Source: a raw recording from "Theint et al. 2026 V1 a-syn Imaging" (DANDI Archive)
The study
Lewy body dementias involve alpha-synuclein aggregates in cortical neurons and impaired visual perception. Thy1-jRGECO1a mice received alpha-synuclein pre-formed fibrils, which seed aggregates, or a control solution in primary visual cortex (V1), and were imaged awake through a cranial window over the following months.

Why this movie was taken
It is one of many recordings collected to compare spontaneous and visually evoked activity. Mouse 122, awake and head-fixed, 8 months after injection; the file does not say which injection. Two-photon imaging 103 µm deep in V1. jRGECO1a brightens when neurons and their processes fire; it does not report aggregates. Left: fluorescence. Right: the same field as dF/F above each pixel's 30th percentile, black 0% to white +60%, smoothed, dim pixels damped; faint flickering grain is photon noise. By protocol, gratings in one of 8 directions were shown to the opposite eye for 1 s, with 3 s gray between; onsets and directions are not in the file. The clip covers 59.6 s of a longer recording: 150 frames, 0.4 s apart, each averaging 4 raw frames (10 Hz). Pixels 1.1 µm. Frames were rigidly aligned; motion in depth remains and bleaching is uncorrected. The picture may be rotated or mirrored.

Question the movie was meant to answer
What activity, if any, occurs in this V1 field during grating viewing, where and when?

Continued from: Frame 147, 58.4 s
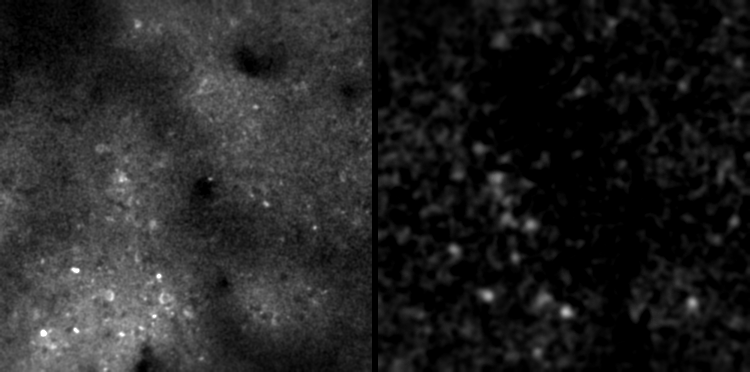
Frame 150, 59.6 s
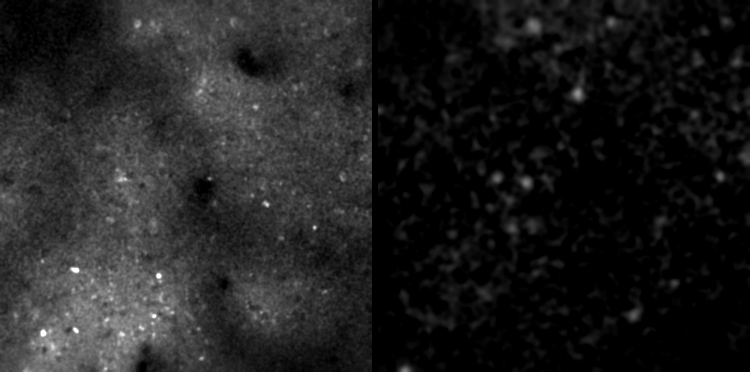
V1 ends the clip in sparse firing, after a brief, weak shared rise. At 58.8 s neuropil rises by about 3 points on both sides of the central vessel, at the moment the 4 s rhythm predicts. The rise is weak alone, but neuropil has now risen at 12 of the 15 moments spaced 4 s from the first activation, more consistently than chance timing would give, so part of the shared activity is probably driven by the gratings.

At 59.2 s neuropil returns to baseline. The stable puncta are dimmer than usual from 57.6 to 59.2 s and recover at 59.6 s, so focus was slightly off and may add to the drop. Of the two lower-field somata seen at 58.4 s, one is already lost by 58.8 s; the other stays bright then, is nearly gone at 59.2 s and does not return when focus recovers, which fits clearance after a burst.

One cell below the upper vessel, faint at 58.4 s, brightens at 58.8 s, survives the drop and remains active at 59.6 s, probably through repeated spiking. Two compact sources that had been active on the near side of the central vessel also return, so neurons there probably resume firing without a neuropil surge.

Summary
Superficial V1 in this field combines many axons and dendrites, seen as neuropil, with upper layer 2 somata that fire sparsely. Spiking and strong input admit calcium, jRGECO1a brightens, and clearance dims it, with a half-decay near 0.11 to 0.18 s in V1 of anesthetized Thy1-jRGECO1a mice [PMC6181368], so a source can vanish between frames without any movement.

The network moved between three states. In broad activations neuropil rose over most of the field, probably from shared input, while changing subsets of cells became active: the largest at 2.8 s (about 24%) and 7.2–7.6 s (19%), then 12.4, 17.6, 30.8, 34.8 and 57.6 s (12–16%), with weaker ones at 4.8, 10.8, 14.8–15.6, 22.8, 24.8, 26.8–28.4, 38.8–39.2 and 50.8 s and a one-sided one at 41.2 s. Most waned within about a second, leaving staggered firing by individual neurons, as at 8.8, 46.8 and 59.6 s. Some cells were active repeatedly: a lower-field ring-shaped soma from 17.2 to 25.2 s, and a rounded soma intermittently from 27.2 to about 58 s.

Field-wide lulls came at 20.4 s (16% below baseline), 29.2, 48.4 and 53.2 s. At 20.4 and 29.2 s stable puncta kept full brightness, so tonic neuropil activity probably lapsed. Movement was strongest at 17.6–18.4 s, and milder shifts or tilt affected parts of 7.6, 15.6–16.8, 30.8, 40.8–49.2 and 57.6–59.2 s.

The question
The movie answers this in part. Activity clearly occurs: sparse somatic firing scattered across the field, plus brief broad neuropil rises. The ring soma at 18.8 s is the firmest single-cell example, because it is visible in the fluorescence and brightens while a nearby stable punctum does not.

Part of the activity follows a 4 s cycle, as the gratings did. Neuropil rose at 12 of 15 moments spaced 4 s from 2.8 s, by about 5 points on average; only about 0.15% of phase-shuffled controls matched this. Puncta brightness, which reports depth movement, showed no such rhythm. About 7 of 58 recurrent cellular sources kept the same period, where chance predicts fewer than one; they include ring-shaped somata in the lower and upper far field. Three other grating recordings of this dataset also lock at 4.0 s, while one black-screen recording, from another mouse, does not. Grating-driven input is therefore the likeliest source, as expected from the reliable neuropil responses to gratings seen in mouse V1 [PMC5519560]; a stimulus-linked arousal response could share in it. The events at 4.8, 12.4, 17.6 and 57.6 s fall off the beat and need spontaneous, arousal or movement-related drive. Without directions or injection identity, tuning and any alpha-synuclein effect cannot be judged.

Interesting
1. The lower-field ring soma was intense at 17.2–17.6, 18.8–19.2, 22.4 and 25.2 s, with dim intervals, mostly without a large neuropil surge and without following the 4 s cycle. This could mean selective drive or high intrinsic excitability. I am confident that it fired repeatedly, but not of the cause. Aligning its trace to gratings and running, across sessions and injection groups, would test this.

2. Neuropil rises sometimes preceded intense firing in individual cells, as at 7.2–8.0 and 57.2–57.6 s, and over the whole clip cellular signals matched the neuropil better 0.4 s after it than 0.4 s before. Shared input may build before a subset spikes, but longer-lasting somatic signals would give the same asymmetry. Confidence is low to moderate. Faster volumetric imaging with an inert structural marker, analysing soma and neuropil separately, could measure the lag.

3. The lulls at 20.4 and 29.2 s took the diffuse signal well below its usual level while stable puncta did not dim. The ordinary baseline may therefore contain continuous axonal and dendritic activity that can be withdrawn across the field within half a second to a second. Confidence is moderate that calcium fell, low as to why. Recording pupil, running and local field potential would show whether the lulls are arousal or cortical-state transitions.

